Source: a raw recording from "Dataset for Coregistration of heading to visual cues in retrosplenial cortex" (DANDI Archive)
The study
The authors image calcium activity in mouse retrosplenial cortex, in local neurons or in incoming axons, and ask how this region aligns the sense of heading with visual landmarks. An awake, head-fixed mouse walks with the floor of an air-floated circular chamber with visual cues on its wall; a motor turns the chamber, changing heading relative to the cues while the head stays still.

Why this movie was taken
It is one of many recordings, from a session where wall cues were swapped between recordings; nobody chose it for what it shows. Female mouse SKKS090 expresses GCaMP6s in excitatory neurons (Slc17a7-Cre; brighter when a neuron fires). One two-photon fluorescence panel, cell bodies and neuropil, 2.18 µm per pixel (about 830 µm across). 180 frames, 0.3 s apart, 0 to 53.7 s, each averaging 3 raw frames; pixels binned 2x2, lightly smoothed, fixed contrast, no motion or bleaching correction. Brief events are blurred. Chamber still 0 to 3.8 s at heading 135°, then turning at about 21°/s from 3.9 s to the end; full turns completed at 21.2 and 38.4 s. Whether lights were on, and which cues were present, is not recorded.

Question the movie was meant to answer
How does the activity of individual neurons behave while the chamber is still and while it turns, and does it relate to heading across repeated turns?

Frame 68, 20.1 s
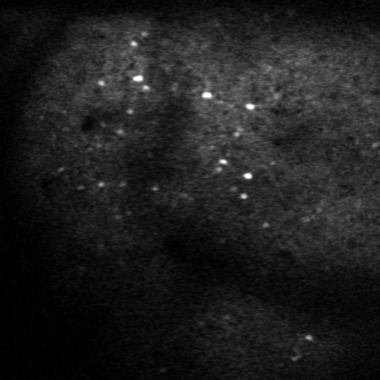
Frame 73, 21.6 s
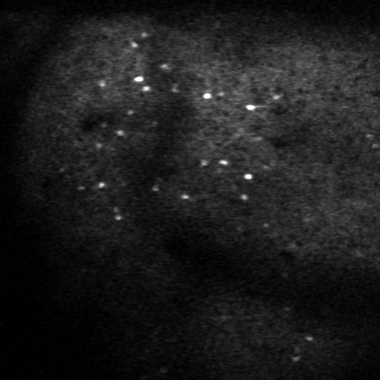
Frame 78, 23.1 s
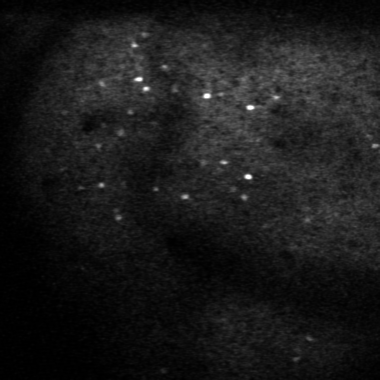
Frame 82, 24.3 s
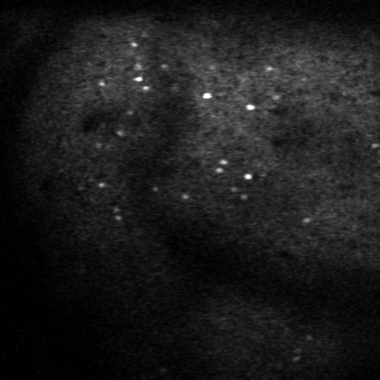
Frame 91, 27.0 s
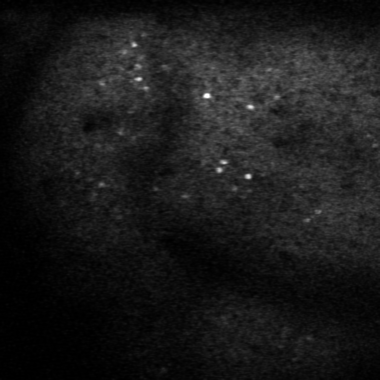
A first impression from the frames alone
One widely distributed ensemble is recruited twice, at headings about 170° apart. Seen: at 19.8-21.6 s and again at 46.8-48.9 s the same cells light together: the second-brightest soma with the same thin process, the top and lower-column cells, several lower cells across the band, and two small structures in the patch beyond the oblique shadow. The notes count nine of 15 sharp risers shared, against about three expected by chance. The group does not reappear at the end of turn two. Inference: this is a recurring network state (arousal, a locomotor bout or internally generated reactivation) that does not follow heading. The match is partial. A cell below and left of the close pair joins only the first event, and a small neighbour of the second-brightest soma and a cell farther right join only the second, so a stable core may combine with changing members. A return to the same focal plane is the main alternative, because the tissue was displaced around both events.

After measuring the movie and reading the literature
Same scattered neurons fire together at unrelated headings
In a mouse walking in a slowly rotating chamber, 24 of 128 active spots in the cortex (mostly cells) lit up together twice while it faced nearly opposite directions, and many of them fired together again in a second recording from the same place; what triggers this is not known, though movement or alertness is the likeliest cause.

First, what could not be shown. No ball, pupil or video trace accompanies these files and there is no z-stack, so the trigger is untested and a small focal contribution cannot be excluded. A substitute test, tissue jolts against recruitments one by one, came out null: 2 of 3 recruitments here and 5 of 7 in the second recording follow a jolt, against 1.4 and 5.4 expected.

What is seen is strong. While a head-fixed mouse walked with a steadily turning chamber, a scattered group of retrosplenial neurons lit up together at about 20 s and 47 s. Of 128 active spots, 44 rise in the first event and 35 in the second; 24 are the same, where shuffles that keep each cell's own rate give about 4.6 and never more than 14. The excess holds across thresholds. The core spans about 0.8 mm on both sides of the dark band. Members also change: 20 of 44 and 11 of 35 joined only one event.

The two events do not follow heading. The mouse faced 118 and -49 deg, and at the three other passes of those headings only 0, 2 and 3 of the 24 rose.

The same plane was recorded again in rec_16005558. The set chosen from the first movie is co-active there, even between distant cells: 0.25 against 0.02 for random sets, and the reverse test also works. Removing displaced frames does not abolish it. The repeat is partial: 17 of 24 join at least one of three main events and 6 of 24 all three. Heading independence is less clear there, since weak recruitments recur near the same heading one turn later.

A change of focus is unlikely as the main cause. At 19.5 s the displaced frame is no brighter; the cells brighten about a second later and fade over about 5 s. Against this, silent dark structures resemble each other slightly in the two events, and in the second event some brightening coincides with displacement.

Movement or arousal remains my best guess for the cause, at about 0.55. Core rise follows shift amplitude by about 0.6 s in both recordings, beyond all 151 circular shifts, but in the main movie this rests largely on two events. An internally generated ensemble is the main rival.

None of four other recordings showed shared members beyond chance, so the result covers one mouse and one plane. The source-paper passages read do not report it. The nearest paper, PMC7438634, shows retrosplenial neurons with a lasting relation to running; what is left is brief group events with partly fixed membership during imposed turning. Averaging and binning could not produce repeated membership 27 s apart (inference).

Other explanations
1. Focal-plane return (first reader's main alternative). Against: core brightness is -3.5 in the displaced frame at 19.5 s and +35 at 0.9-2.1 s later, then decays over about 5 s with the image back in place; an equal shift at 17.7 s gives +0.1; co-activity in the second movie survives dropping displaced frames. For: dark, silent structures resemble each other in the two events (r = 0.23, exceeded by 0.2% of random window pairs; all silent pixels 0.20); image match dips to 0.706 at 46.8 s, when the core is already +19 in a displaced frame. The needed z-stack does not exist. As main cause: 5%.
2. Two-peaked heading tuning. Against: three passes without recruitment; no core cell has turn-to-turn correlation above 0.3 (0 of 24). For: in rec_16005558 weak core recruitments do recur near the same heading one turn later (10.2 and 27.9 s; 14.7 and 31.2 s), although its two strongest (21.0 and 35.4 s) recur only weakly (z 1.6 and 0.8) and turn-to-turn correlation is 0.11. As cause of the two main events: 4%.
3. Internally generated ensemble without movement. For: no jolt-by-jolt link. Against: amplitude coupling in both recordings. 25%.
4. Unrecorded external event (noise, light, cage contact). Cannot be excluded, and would act largely through arousal. About 10%.
5. Chance overlap of busy cells: rejected by the shift null and the second recording, under 1%.
6. Change in chamber speed: heading steps stay near 42 deg per 2 s (41-44) through both events (record); changes under 2 s not resolved here.

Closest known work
Nearest: PMC7438634 (opened): two-photon imaging of mouse RSC; locomotion modulates RSC neurons more than V1, and each neuron's run-speed correlation is stable between sessions 1-2 weeks apart (CaMKII R = 0.41). Same: RSC excitatory cells with a lasting relation to movement. Differs: continuous run-speed correlation, not brief group events; no imposed turning. What is left as new is only the brief, all-together, partly fixed membership during imposed turning, in one plane.
PMC11136495 (opened): groups of neurons across dorsal cortex, retrosplenial included, align with walk or whisk bouts, similarly with and without online z-correction. Differs: no heading task.
PMC8376248 (opened): visual-cortex ensembles with stable core and flexible members over weeks. Differs: area and task.
PMC10082791 (source, passages opened): same data; heading only.
PMC5557927 (search abstract only): RSC place-cell-like sequences during locomotion; position-coded.
PMC9761682 (search abstract only): environment symmetry drives multidirectional RSC tuning, which should repeat at the same headings; the two main events do not.

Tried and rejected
First registration script failed on an unsupported argument, rewritten; a check had a syntax error, rerun as a check. Zero-lag correlation of shift with core fluorescence: 0.00 outside events, -0.10 overall. The event-level jolt test came out null and lowered the movement reading from about 0.75 to 0.55. The p < 0.0005 that a check would suggest is limited by only about 150 distinct shifts; it is 0 of 151. Member overlap in rec_16005554, 573, 571, 567: 3, 6, 1, 4 shared against nulls of 4.3, 2.6, 4.4, 1.9, with 99th percentiles 10, 6, 9, 5; population rise follows shift in 571 and 567 (r 0.50, 0.40) but not in 554 and 573 (p 0.41, 0.16). Cell matching of 571 to 573 failed because the fields did not align (peak about 5 SD against 33 SD for main and 558), so its null result is not evidence.
Processing: 3-frame averaging and 2x2 binning blur order below 0.3 s and merge small structures, but could not create the same members 27 s apart. The excerpt is 540 of 7,550 raw frames, so how often the group fires is unknown. Some ROIs saturate (fixed contrast), which affects amplitude rather than membership counts (inference).

